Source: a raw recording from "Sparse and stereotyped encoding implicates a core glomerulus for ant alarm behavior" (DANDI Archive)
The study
The authors image odour-evoked calcium signals in the antennal lobe, the first smell centre of the brain, in living clonal raider ants (Ooceraea biroi). They ask how alarm pheromones are represented across its glomeruli, and how alike this is between individuals. Alarm pheromones, general odorants and a paraffin oil control were tested.

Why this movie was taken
It is one of many recordings, from the general odorant set. A transgenic worker, 60 days into adulthood, expresses GCaMP6s in olfactory sensory neurons, whose axons end in the glomeruli; brightness rises with calcium. 48% ethanol is given from 2.3 to 7.3 s. Right antennal lobe, two-photon; up is lateral, right is anterior, though the picture may be rotated or mirrored. Left panel: fluorescence, dim planes brightened. Right panel: rise over the first two volumes, black (0% or less) to white (+150%); falls are not shown. 40 volumes, about 1.2 s apart, 0 to 47.18 s; 0.385 µm per pixel. Each frame is a maximum projection of 8 of 33 planes (35-140 µm deep), so depth is lost. Sideways shifts were corrected, but depth drift and bleaching were not; movement can cause speckle, patches or bright edges on the right.

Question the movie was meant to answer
Does calcium in the antennal lobe change with ethanol, and if so where, when and for how long?

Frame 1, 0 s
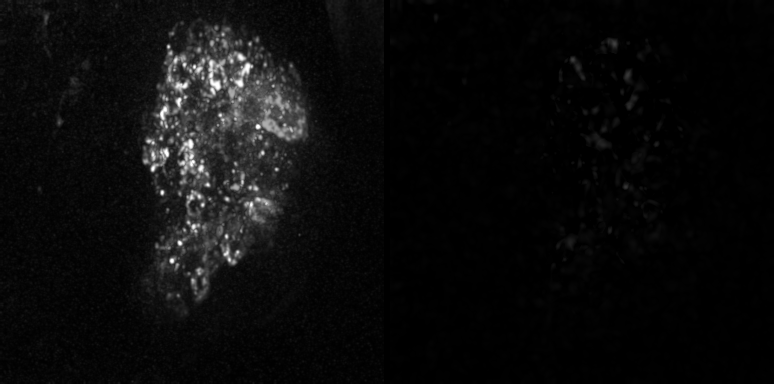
The antennal lobe is at rest, before the ethanol reaches the antenna. What we see are the axon endings of olfactory sensory neurons, whose cell bodies lie out in the antenna. In insects generally, neurons sharing an odorant receptor converge on the same glomerulus, so an odour becomes a spatial pattern of active glomeruli; clonal raider ants have about 500. There the axons synapse onto projection neurons and local interneurons, which are unlabelled here. When an odorant opens the receptor channels, the neurons fire, calcium enters their terminals and GCaMP6s brightens, reporting sensory input rather than the lobe's output. GCaMP6s decays over a second or more, and volumes come every 1.2 s, so single spikes will not be resolved.

Resting GCaMP6s already outlines the lobe: bright puncta and partial rings probably mark axon bundles and terminals around glomerular edges, and a broader, evenly lit region on the anterior side may be one or more glomeruli. Brightness here mixes resting calcium with sensor amount and axon density, so it does not rank activity. The faint scattered rises fill no clear glomerulus; this volume is part of its own baseline, so they probably reflect noise, slight movement or weak spontaneous firing. Ethanol, from 2.3 s, tests which glomeruli its receptors feed.

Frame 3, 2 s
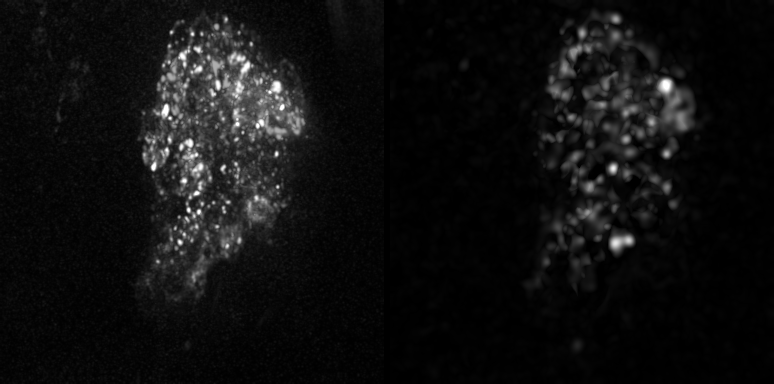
The lobe appears to have shifted in depth just as ethanol was switched on, so calcium entry cannot yet be separated from movement. In the second volume the resting axon pattern was unchanged and rises were negligible. By this volume, the third, the ring-like terminals near the medial end have blurred or gone, and different puncta have come into view across the lobe. Even fibres outside the lobe look different, which points to the tissue moving rather than to receptor input. Perhaps the ant reacted to the stimulus, or its muscles or gut moved the brain.

The rises are small patches interleaved with unchanged spots, unlike the filled, compact glomeruli expected from converging sensory axons. The best candidate for real input is the broad anterolateral region, which rises moderately over a coherent area, but its sharp neighbouring spot and the bright patch on the anteromedial edge could be axon structures newly in view. An ethanol response should persist or grow in fixed glomeruli while the odour lasts.

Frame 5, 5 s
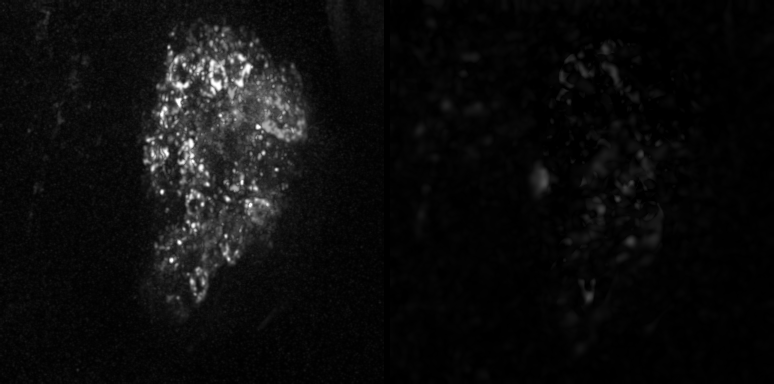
The lobe has slid back to about its resting depth, and most of the apparent response has vanished with the shift. The displaced pattern held through the 4 s volume; one volume later the ring-like axon terminals near the medial end are sharp again and the widespread rises are almost gone. Ethanol is still flowing, and GCaMP6s would probably not clear so completely in one volume, so those rises were mainly movement. The anterolateral region, my earlier best candidate, has also lost its rise, so it was probably not responding to ethanol.

One new candidate remains: a compact, smooth, moderate rise at the posterior edge of the lobe, absent at 4 s. Its shape suits sensory axons loading calcium together in one dim glomerulus, though a small leftover shift at this edge could mimic it. Weaker rises in the centre and along the anteromedial edge are less convincing. Persistence at this depth would favour sensory input.

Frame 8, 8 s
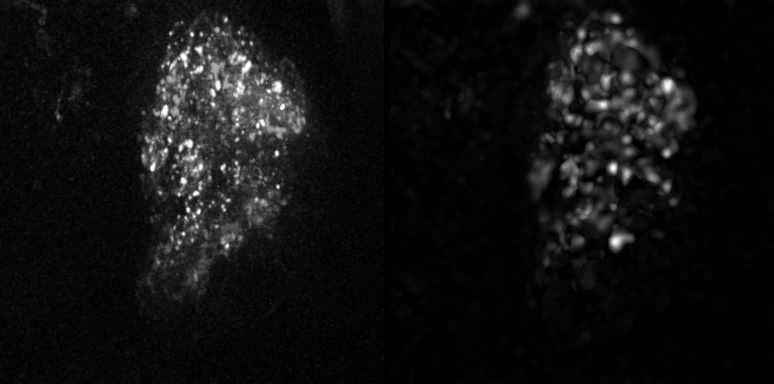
The lobe has moved in depth again, so most of the widespread rise at 8 s is probably movement, not ethanol input. The medial ring-like terminals are still sharp at 6 s, begin to change at 7 s and are lost by 8 s. The anterolateral region, its neighbouring spot and the anteromedial patch brighten together, as in the first shift, suggesting the tissue returned to a similar displaced position. Ethanol ended at 7.3 s; perhaps the ant reacts to odour or airflow changes, but two shifts could also be coincidence or a recurring body movement.

The more informative volume is 6 s. With the resting axon pattern largely in place, an anteromedial glomerulus brightened by about 40%, with weaker rises centrally and posteromedially, then faded to about 13% by 7 s. One-sided crescents on the lateral rings show a slight offset, but similar crescents were there at 5 s, when this glomerulus was quiet, so brief calcium entry into its sensory terminals is the better reading. In another ethanol recording from this ant the same glomerulus gives the strongest response. The posterior-edge rise persists from 5 s and is largest at 8 s, about 36%; the first displacement left it at about 2%, so this shift alone does not explain it.

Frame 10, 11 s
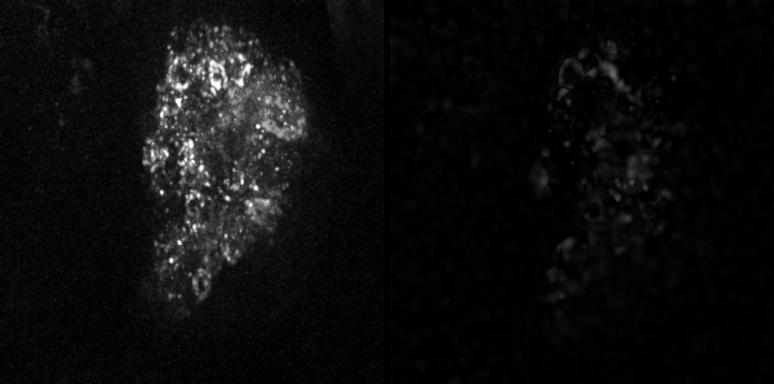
The lobe has returned close to its resting depth, and the widespread rises have collapsed with it, so most of the rise at 8 and 10 s was movement. The displaced pattern held at 10 s, slightly weaker. By 11 s the medial ring-like axon terminals are sharp again, while the anterolateral region and anteromedial patch have lost their rises, as after the first shift. The thin lateral arcs left over probably mark imperfect realignment.

The posterior-edge rise outlives the shift and is the strongest candidate for sensory input. It was absent in the displaced lobe at 4 s but has been present in both positions since 5 s, which movement alone explains poorly. It falls from about 36% at 8 s to 16% at 11 s, a gradual decline that fits sensory terminals clearing calcium after ethanol ended, with lingering odour, continued firing or slow GCaMP6s decay setting the pace. In another ethanol recording from this ant a patch in the same place rises in the same volume, and with 3-hexanone it stays flat, so an ethanol response is likely. A second smooth, weak rise, central and slightly anterior, could be another glomerulus, but needs to persist to be convincing.

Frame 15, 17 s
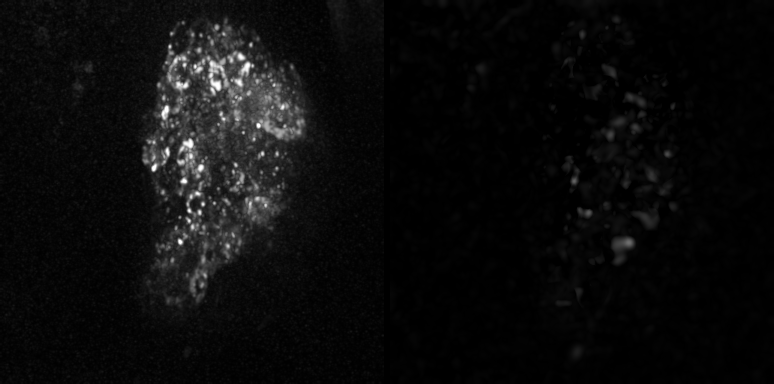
The posterior-edge glomerulus-like patch has returned to baseline, as expected if calcium was clearing from sensory terminals. Its rise was about 11% at 12 s, lingered faintly at 6-8% at 13 and 15 s and was gone by 16 s, more than 8 s after ethanol ended. At 16 s the lateral ring arcs closely match those at 11 s, suggesting a similar position, yet the posterior rise is absent. That argues against a permanent offset and supports a response that decayed, although one trial alone cannot prove the link to ethanol.

At 12 s the central-anterior rise spread into the anteromedial glomerulus that had brightened at 6 s, then largely faded by 13 s. A weak second burst of sensory input there is possible.

A different compact rise, on the anteromedial margin, now looks glomerular, but it is present at 13 and 15 s, missing at 16 s and back at 17 s. GCaMP6s would be unlikely to clear and refill so abruptly, and the ring-like axon terminals there change in step. The lobe is therefore probably making smaller depth shifts, which also explain the speckle at 15 s.

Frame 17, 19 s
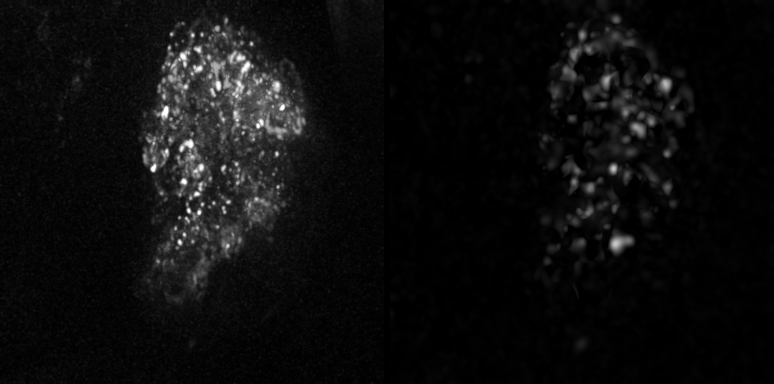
The lobe is moving in depth again, and the widespread rise is better explained by a different set of axons coming into view than by a new wave of sensory input. The shift builds over two volumes. At 18 s the medial ring-like terminals are still visible while rises begin around the lateral rings and in the anterolateral region; by 19 s those medial rings are gone and small rises are scattered throughout the lobe, interleaved with unchanged gaps. Sensory axons responding together would instead fill whole glomeruli.

The anterolateral spot and anteromedial patch brighten together as in the earlier shifts. The anteromedial rise has lasted from 17 to 19 s, but its strengthening with the displacement again favours movement.

This shift comes about 12 s after ethanol ended, which weakens my suggestion that the odour or airflow triggered the movements. A recurring body movement, perhaps of muscle or gut, now seems likelier. The posterior-edge glomerulus-like patch, which stayed raised in the displaced lobe at 8 and 10 s, is at baseline here, so displacement by itself does not light it up.

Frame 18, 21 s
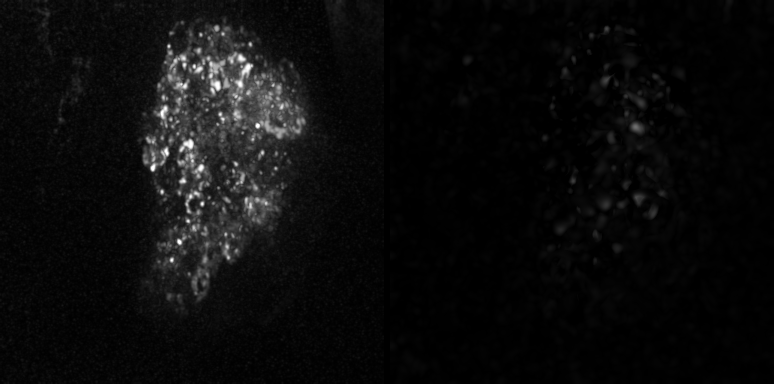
The lobe has slid back near its resting depth within one volume, and most of the apparent activity has gone with it, so the rise at 19 s was mainly movement, not a late wave of sensory input. The medial ring-like axon terminals are sharp again, and the anteromedial rise that had strengthened by 19 s has almost vanished, faster than GCaMP6s would probably clear. This excursion was fully displaced for only one volume, against two in each of the earlier ones. Unequal gaps between the three suggest an intermittent body movement rather than a steady rhythm.

One compact central-anterior rise remains at both depths, though weaker. It lies well lateral of the 11-12 s rises, by roughly 20 µm, so it is not the same glomerulus active again. It had grown as the lobe shifted from 17 to 19 s, so axons not quite realigned are likelier than sensory firing. Paired crescents around the anteromedial patch also favour some remaining misalignment. The posterior-edge glomerulus-like patch stays at baseline, so there is no sign of a second response there.

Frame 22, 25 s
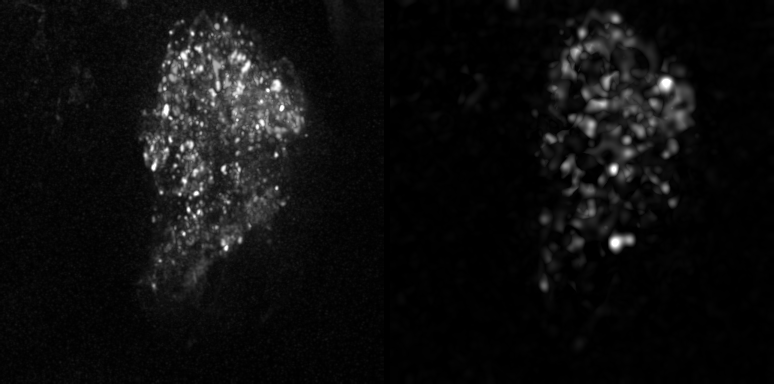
The lobe makes a fourth full depth excursion, so the widespread rise at 25 s is again better explained by displaced axons than by sensory input nearly 18 s after ethanol ended. It builds unevenly: a small shift at 22 s reverses by 23 s, then a larger one grows through 24 s, while the medial ring-like terminals are still visible, and erases them by 25 s. Fibres outside the lobe fade too, and the anterolateral spot and anteromedial patch brighten together as before.

The central-anterior rise is present at 21 and 22 s, nearly gone at 23 s and back at 24 s, so it follows position and is probably not sustained firing. A small chain of rises on the posteromedial margin stands out at 23 s, when the rest is quiet, and one spot persists to 25 s; it could be sensory input or an edge shift.

Full excursions now begin about 6, 11 and 6 s apart. With the smaller shifts around 13-15 s, a loosely repeating body movement is possible, softening my earlier argument against rhythm.

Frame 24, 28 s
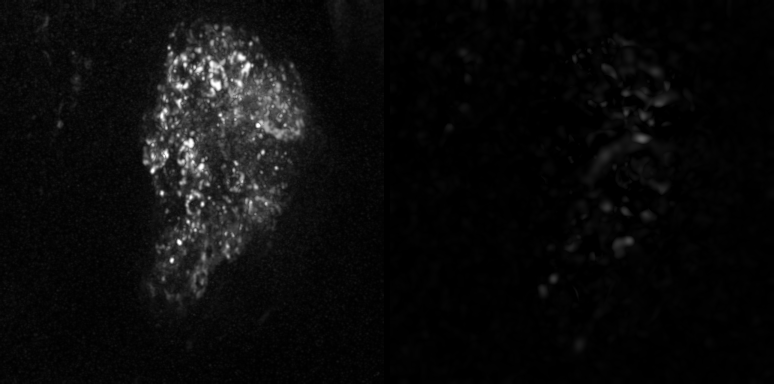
The lobe stayed displaced through 27 s, then slid back near its resting depth within one volume, and nearly all of the apparent activity went with it. The rises at 25 and 27 s occupy almost the same spots, as expected if the same off-depth axons stay in view. By 28 s the medial ring-like axon terminals are sharp again and the strong anterolateral spot is gone, too abruptly for calcium clearance reported by GCaMP6s. Like the first two excursions, this one lasted about two volumes and ended quickly. Its onset was gradual, whereas the first began within a single volume, so the body movement recurs without a fixed time course.

A faint, smooth central arc remains, with weak rises along the anteromedial margin; these probably mark imperfect realignment, although weak firing is possible. The posteromedial spots survive in both positions, though much weaker at 28 s, so they may reflect sensory activity, but their appearance about 16 s after ethanol ended makes a direct odour response unlikely. The posterior-edge glomerulus-like patch shows no second rise.

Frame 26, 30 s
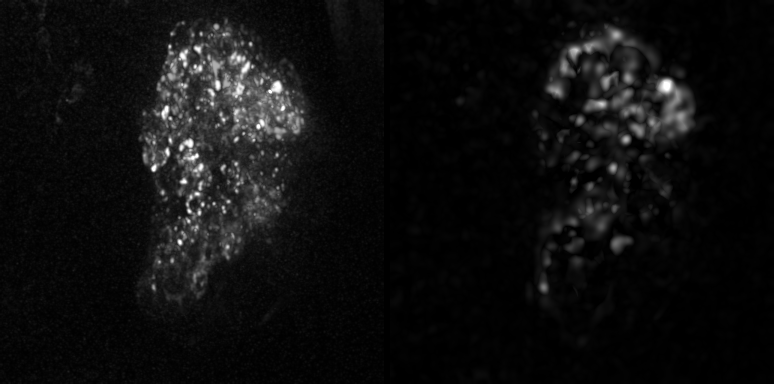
The lobe is moving again, about 23 s after ethanol ended, so this broad rise is better explained by displaced axons than by calcium entry. The route is not simple. At 29 s the lobe lies slightly beyond rest, away from the usual displaced position: small rises edge the lateral rings, as at 11 and 16 s, and a smooth central-anterior patch appears, while the anterolateral region stays quiet. By 30 s the lobe has swung the other way; that patch is largely gone, and the anterolateral region and its sharp spot rise strongly, as in earlier excursions.

This time parts of the medial ring-like terminals remain visible. The medial end may be displaced less than the lateral side, through tilt or deformation, or the shift may still be building, perhaps partway through the volume's scan. The anteromedial patch, present at 28 s, nearly vanishes at 29 s and returns at 30 s, again following position rather than GCaMP6s kinetics.

A posteromedial spot persists throughout but now merges into an edge-like streak, which weakens my sensory reading. The excursion starts about 5 s after the last, supporting a loosely recurring body movement.

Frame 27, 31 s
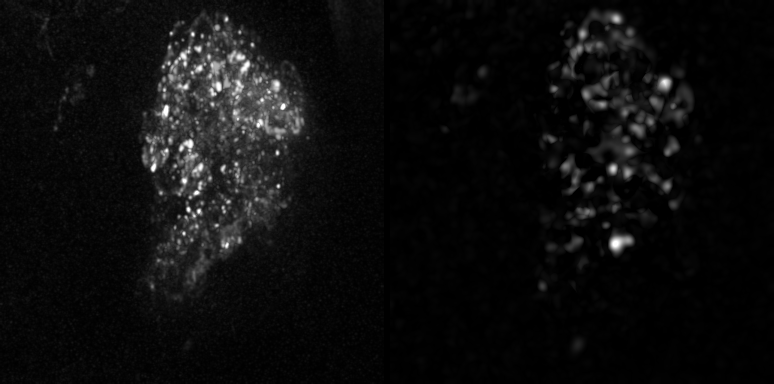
The lobe completes its fifth full depth excursion, so the scattered rises still mostly reflect displaced axons rather than sensory firing 24 s after ethanol ended. The medial ring-like terminals, partly visible at 30 s, are now lost, which favours my reading that the shift was still building then. Structures beyond the lobe's posterior and medial borders also appear or brighten, as expected if tissue is moving rather than glomeruli responding.

The anterolateral region, smoothly raised at 30 s, now dims into an arc around a darker centre while a ring of terminals comes into view there. This probably shows another level of the same glomeruli, although some calcium clearance cannot be excluded. Meanwhile the anteromedial patch strengthens, as in earlier full displacements.

The posteromedial streak has nearly vanished, further weakening the case for sustained sensory input there. A smooth central rise around a darker centre reappears where it stood at 4, 25 and 27 s, so it belongs to the displaced view and is not a new response.

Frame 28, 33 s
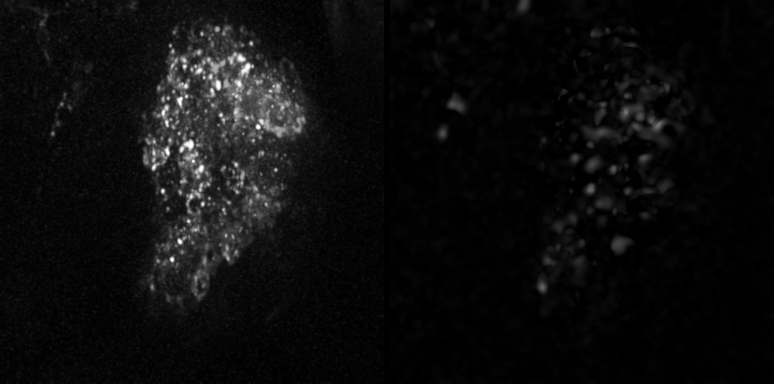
The lobe has slid back toward its resting depth within one volume, and most of the rises collapse with it, so they again reported displaced axons rather than sensory firing. The medial ring-like terminals are sharp again, and the anterolateral spot is much weaker. Like the third excursion, this one stayed fully displaced for only about one volume after a gradual approach.

The return is incomplete. Fibres beyond the posterior border now appear brighter than at baseline, and a crescent bounds a dark spot below the anterolateral region. The lateral arcs seen when the lobe passed beyond rest at 29 s are missing, so the tissue has probably stopped short rather than overshooting.

A smooth central rise is still there, but in a different shape and slightly more lateral and posterior, so it is probably not one steadily active glomerulus. The anteromedial patch weakens without vanishing, and posteromedial spots are present again; weak firing is possible, but neither is a convincing response 25 s after ethanol ended. The posterior-edge patch still shows no second rise.

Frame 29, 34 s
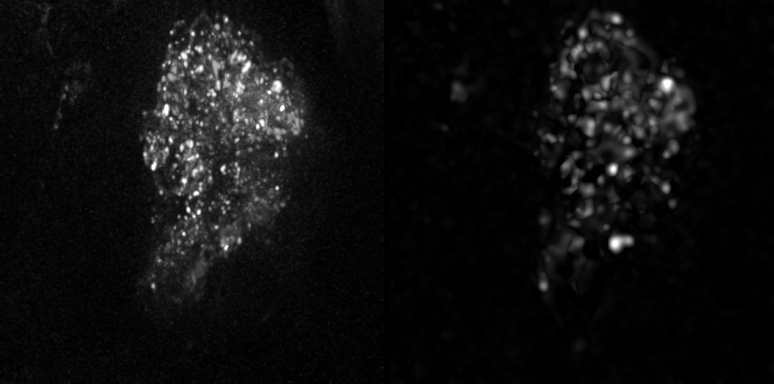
The lobe is displaced again within a single volume, its sixth full excursion, so this widespread rise almost 27 s after ethanol ended is again better explained by off-depth axons than by sensory firing. The medial ring-like terminals that were sharp at 33 s have blurred away, and the fibre spots beyond the posterior border dim as rises appear across the lobe. The anterolateral spot and anteromedial patch brighten together, as before. Rises edge the lateral glomeruli and leave darker centres, whereas calcium entering converging terminals should tend to fill a glomerulus.

The onset is abrupt, like the first excursion and unlike the gradual ones between, and it follows the last full displacement by only about two volumes. The body movement therefore looks irregular rather than rhythmic.

One posteromedial spot stays bright in both positions, so weak local firing remains possible there, but it lies on an edge and has no clear link to ethanol.

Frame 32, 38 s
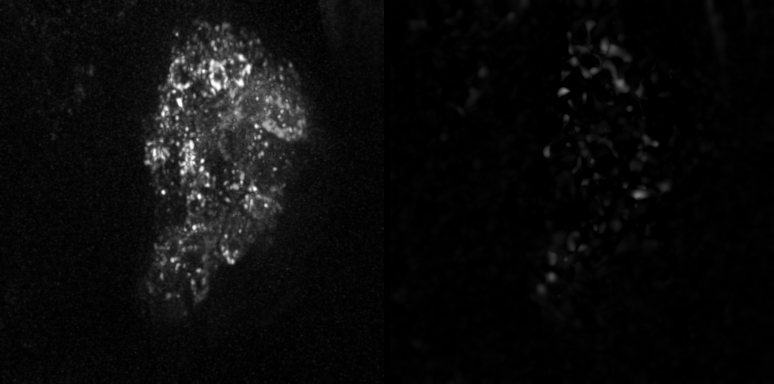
The lobe stays displaced through 36 s, then swings back within one volume, passing slightly beyond its resting depth. It takes most of the apparent activity with it, so these rises again reported off-depth axons rather than sensory firing about 30 s after ethanol ended. Three fully displaced volumes make this the longest excursion so far, adding to the irregularity of the body movement.

The lobe was not quite still while displaced. The anterolateral region fades by 36 s while its neighbouring spot stays bright, and the anteromedial patch dips at 35 s and recovers. The smooth central rise holds for all three volumes, but it has the same shape as in earlier displacements, including 4 s, and it collapses at 38 s as the medial ring-like terminals sharpen. It therefore marks a level of the lobe, not active terminals.

The posteromedial spot fades at 36 s and only weak spots return at 38 s, so its apparent persistence no longer supports local firing. The small anterior rise and the lateral arcs resemble the overshoot at 29 s. The posterior-edge patch stays at baseline in both positions.

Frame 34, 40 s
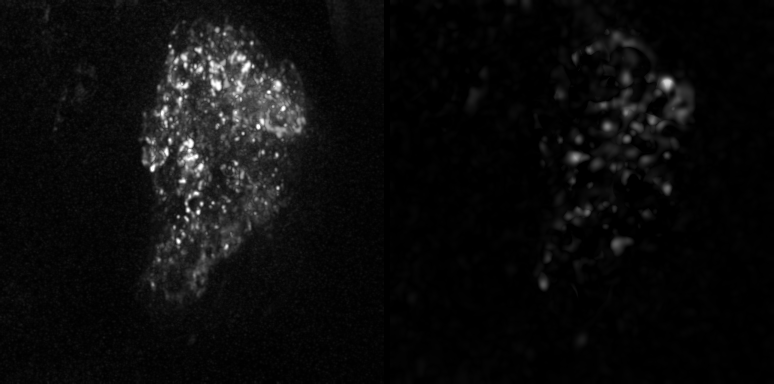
The lobe begins a seventh, partial depth excursion, more than 30 s after ethanol ended, so these rises again probably reflect off-depth axons rather than calcium entering sensory terminals. The build-up takes two volumes. At 39 s the medial ring-like terminals start to break up while small rises spread through the centre and along the posteromedial border, yet the anterolateral spot is nearly absent and that region stays mostly quiet. By 40 s the anterolateral spot and the anteromedial patch brighten together, more weakly than in most full displacements, and an arc follows the lateral border, as expected of shifting tissue. The medial end and centre change before the anterolateral side, the reverse of 30 s. The lobe may tilt or deform, but each volume is scanned plane by plane over about 1.2 s, so a jump partway through a scan could also displace some depths and not others.

One compact posterior-central rise is strong in both volumes. It could be local firing, but it appeared with the shift and looks more like a single axon structure than a filled glomerulus. The posterior-edge patch, my best candidate for an ethanol response, shows no second rise.

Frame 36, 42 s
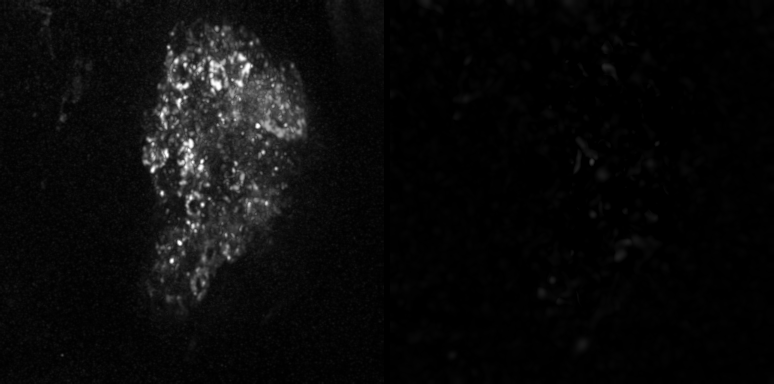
The lobe settles back to its resting depth over two volumes, and nearly all the apparent activity goes with it, so the partial seventh excursion again reported off-depth axons. By 41 s the anterolateral spot and region have dropped away and the medial ring-like terminals are already sharper, while small rises linger through the centre. By 42 s those are almost gone too. This staggered return fits tilt or deformation, or movement during the scan, and shows that the rapid, one-volume return is not a constant feature either.

The posterior-central rise becomes a thin sliver beside a dot at 41 s and only faint streaks at 42 s, which favours a shifted axon edge over local firing. The anteromedial patch almost disappears at 41 s and is barely present at 42 s, again unlike smooth GCaMP6s decay.

The lobe is now close to baseline about 35 s after ethanol ended, and the posterior-edge patch stays quiet. There is no sign of a lasting rise in sensory-terminal calcium, though a loss of about 9% in resting fluorescence, probably bleaching, could hide a weak one.

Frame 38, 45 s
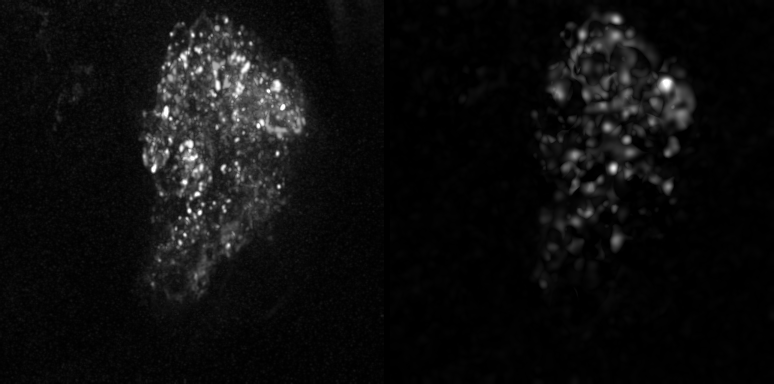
The lobe makes its eighth depth excursion almost 38 s after ethanol ended, so the widespread rise is again better explained by off-depth axons than by sensory firing. It builds over two volumes. At 44 s small rises spread through the centre and the anterolateral spot is weaker, while the most medial ring-like terminals remain visible. By 45 s those rings are lost, the anterolateral spot and its surrounding region are strongly raised, and an outline of terminals around a larger posterior glomerulus emerges.

Thin streaks near the anteromedial margin at 44 s shrink to a spot by 45 s, as expected of shifting axon edges. A compact central spot brightens through both volumes, but only with the movement.

A smooth posterolateral patch appears at 45 s. It is not the posterior-edge candidate from 5-15 s, which lay about 34 µm further medially and is at baseline now. The displaced lobe therefore still fails to reproduce the candidate's rise, which favours sensory input during the ethanol trial over movement.

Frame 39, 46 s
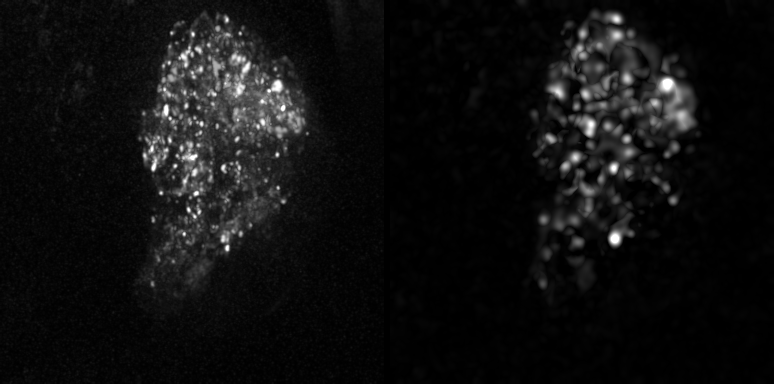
The lobe moves further from its resting depth, so the stronger, more numerous rises almost 39 s after ethanol ended still mainly report axons entering the imaged planes, not a late wave of sensory firing. The terminals outlining the larger posterior glomerulus at 45 s have broken into scattered puncta, and the fine texture at the medial end has blurred into haze, as expected if the focus has moved past them.

The anterolateral spot and region stay raised, with darker gaps, while the anteromedial spot, moderate at 45 s, becomes one of the brightest. These are the structures that brightened in earlier displacements. A compact posterior-central rise also strengthens, but only with the shift, so local firing is unproven.

The posterolateral patch brightens into a wedge, following the displacement. The separate posterior-edge patch stays within about 2% of baseline even in this, the largest displacement of the recording so far, which further weakens movement as an explanation for its earlier rise.

